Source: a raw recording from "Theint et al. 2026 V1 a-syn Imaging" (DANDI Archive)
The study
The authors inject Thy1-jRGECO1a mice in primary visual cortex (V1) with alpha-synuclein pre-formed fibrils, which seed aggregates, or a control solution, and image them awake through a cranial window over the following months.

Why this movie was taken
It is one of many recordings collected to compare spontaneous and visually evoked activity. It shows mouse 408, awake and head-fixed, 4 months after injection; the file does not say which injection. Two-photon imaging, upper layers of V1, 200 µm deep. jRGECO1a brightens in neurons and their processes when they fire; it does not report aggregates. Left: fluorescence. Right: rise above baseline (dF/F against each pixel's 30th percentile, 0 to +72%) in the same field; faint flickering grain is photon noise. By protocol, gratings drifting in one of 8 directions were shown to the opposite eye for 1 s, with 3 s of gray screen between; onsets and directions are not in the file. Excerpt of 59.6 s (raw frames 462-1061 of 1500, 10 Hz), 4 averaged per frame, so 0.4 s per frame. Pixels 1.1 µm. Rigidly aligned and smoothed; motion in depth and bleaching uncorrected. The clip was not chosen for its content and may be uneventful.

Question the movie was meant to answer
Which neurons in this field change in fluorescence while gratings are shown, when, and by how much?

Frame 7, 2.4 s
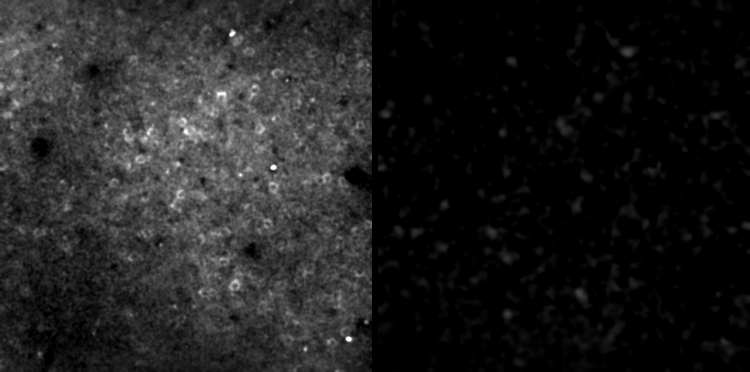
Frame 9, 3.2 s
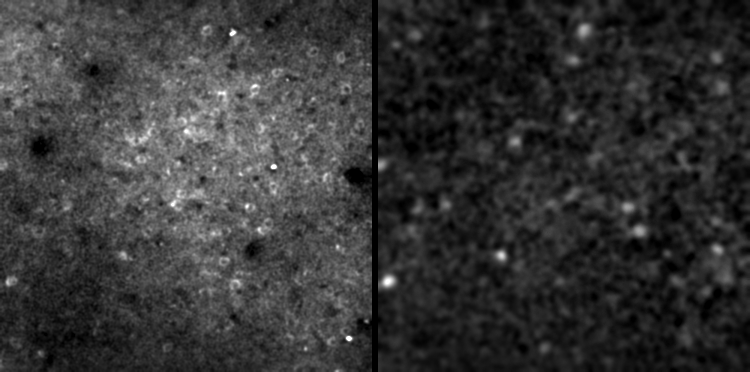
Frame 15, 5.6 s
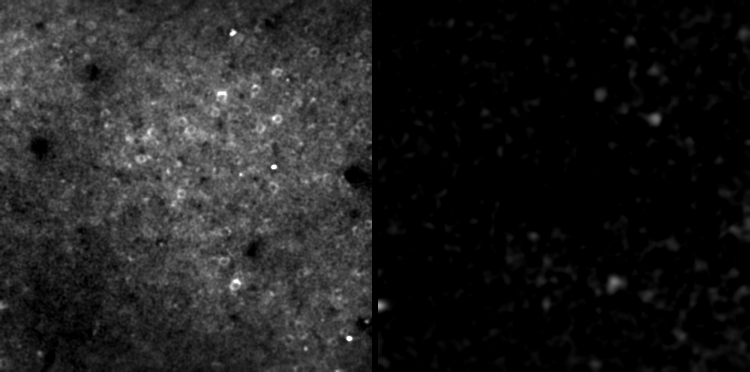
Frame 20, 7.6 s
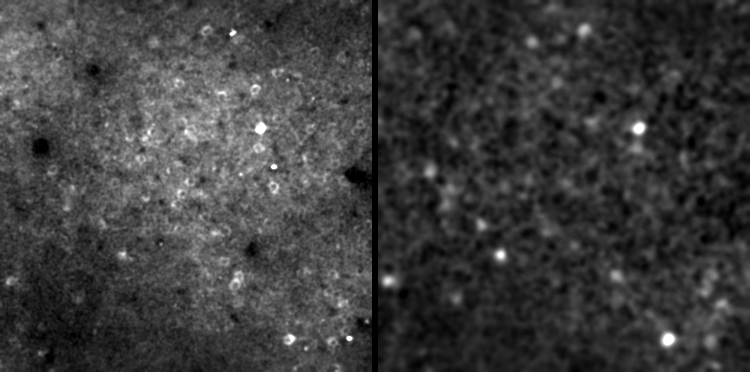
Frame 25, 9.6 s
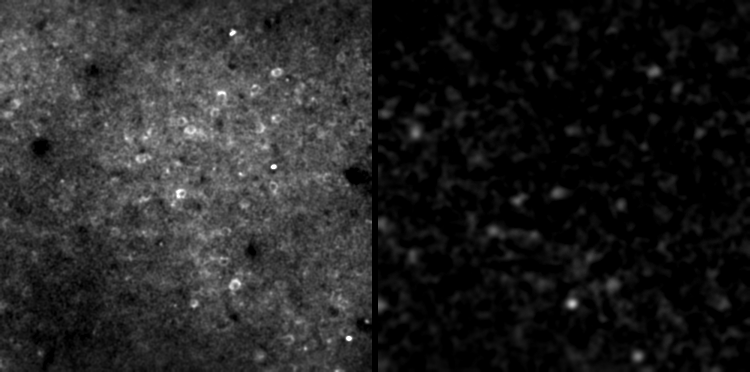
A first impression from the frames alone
The late cells replay one response sequence after exactly 32 s, as if eight gratings came in a fixed repeating order. Clear responses in the notes can be assigned to 4 s cycles starting at 0.8 s (cycle 0). The ring below the centre answers cycles 0, 1, 5, 8, 9 and 13, the lower-right ring 3, 6, 11 and 14, and the small cell 2, 7 and 10. Cycles 0-6 read ring, ring, small, lower-right, none, ring, lower-right, and cycles 8-14 read exactly the same. The two 'none' cycles, 4 and 12, hold two of the lower-left cell's strongest peaks (17.2 and 49.2 s), also 32.0 s apart. The sheets agree where sampled: the same lower-right pair is raised at 13.6 and 45.6 s and again at 25.2 and 57.6 s, and the ring below the centre at 4.8 and near 37.2 s. Eight gratings of 4 s last 32 s, so the inference is that the eight directions were shown in a fixed order. Relative tuning could then be recovered without the stimulus log, which the summary said was impossible. The pattern was found after the fact, covers under two repeats and relies on thresholded responses; some weak rises in other cycles were not counted.

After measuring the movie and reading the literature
Visual responses repeat every eight gratings
In four of five recordings made while mice viewed moving stripes, cells in visual cortex repeated their pattern of responses after 32 seconds, as expected if eight stripe patterns were shown again in the same order, but no stimulus log was available to confirm it.

A V1 neuron tuned to direction answers when its preferred grating returns. If eight gratings come round in an unchanging order, one every 4 s, each tuned cell should repeat its responses after 32 s. The first reader inferred this from three cells. The decisive tests, the stimulus log and the full 150 s, were not available.

In the main movie the pattern is there. Three of the four named cells correlate with themselves 32.0 s later at 0.86, 0.79 and 0.74, above any other cycle lag. Some weak responses have no partner, the fourth cell answers almost every cycle, and another bright ring does not repeat. Across the field, 15 of 150 detected cells exceed r 0.5 at 32 s against 4.2 expected from shuffled cycles. Against this, 16 do so at 44 s, where 7.8 are expected. Similarity at eight cycles exceeds seven and nine (p 0.0007) and survives dropping the named cells, but correction over all lags leaves p 0.06-0.11 in this movie alone.

It recurs in 3 of 4 other grating movies (p 0.0002-0.0005), making 4 of 5, from two mice. Mouse 627 does not show it convincingly (p 0.08). The one spontaneous movie has no 32 s peak in its autocorrelation, although lag 8 was nominally its best lag in some windows and in-order matching gave p 0.03; the test detects planted repeats only from about two noise units, so weak repeats could be missed.

Processing is unlikely to have made it. Four-frame averaging blurs within 0.4 s, rigid alignment and trimming act on single frames, and the analysis used the fluorescence panel with local surround subtracted, not the percentile-based dF/F panel; no frames are duplicated. Excerpting matters differently: each clip holds under two blocks, and slow drift favours some lags, so the decline with lag was removed. The movies start at different raw frames, so a fixed cut cannot create the repeat.

A list of eight repeated within a recording is the best explanation (about 92%) for the four positive recordings. The cause is inferred. Fresh shuffles fit poorly. A single list across recordings is only hinted at (p 0.03, post hoc), and one shuffle reused per recording fits as well. Tuning would carry no direction labels.

The source paper could not be opened, and the record does not mention order, so the Methods may already say this. The nearest opened work, PMC10849505, shows mice a fixed repeated sequence by design. What remains is a practical inference about these files, not new biology; possible order effects are untested.

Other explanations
(1) Chance or post-hoc assignment from three cells: the peak survives dropping those cells and recurs in 3 of 4 other grating movies. <1%.
(2) Order freshly shuffled in each block: tested. In-order matching beats reshuffled second blocks at p 0.0002 in three movies and 0.0026 in rec_16235992; in simulations, fresh shuffles reached p<0.01 in 8% of 40 runs at the largest amplitude and 0% at the others, and never p<0.001. About 4%; remains open for rec_16236109.
(3) Internal replay or a slow 32 s rhythm not driven by the list: not seen in the spontaneous movie, but that is one movie of another mouse, and the same statistic detects a planted repeat in 30 of 150 cells only from about 2 noise sd (92% of runs; 0% at 1 sd). About 3%.
(4) Processing or motion artefact: no duplicated frames; see full report. <1%.
(5) One shuffled list drawn per recording and then reused, rather than one list for the study: not excluded.

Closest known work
Nearest opened: PMC10849505 (passages): mouse V1 L2/3 two-photon imaging with a fixed ABCD sequence repeated over days. Same: an ordered visual list repeated with gray periods, and cells following it. Differs: order designed and known; expectation studied.
PMC9981605 (opened, passages): V1 gratings in random or predictably rotating order at 4 Hz without gaps; the order is known.
PMC8643497 (opened with find terms, no match): cortical circuit dysfunction after alpha-synuclein seeding.
PMC6181368 (abstract only): Thy1-jRGECO1a mouse lines. PMC6448874 (abstract only): drifting-grating tuning in mouse V1.
Left as new: only the inference, from cell activity, that the list repeats in these files. No paper doing this was found in a small search.

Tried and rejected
First spike-in reported 50 of 50 detections, but lag 8 was already nominally top in the unspiked movie, so it was invalid; replaced by a matched fixed-order against fresh-shuffle spike-in. A first cycle-mean analysis cut at the activity trough gave weaker results (rec_16235992 p 0.18, rec_16236109 p 0.44); replaced by the time-resolved version over ten window phases. Opposite-direction pairing was inconsistent between movies. Onset phases modulo 40 raw frames differ (about 22, 5, 2, 17), so list position cannot be read from raw frame numbers. The full 150 s could not be folded.

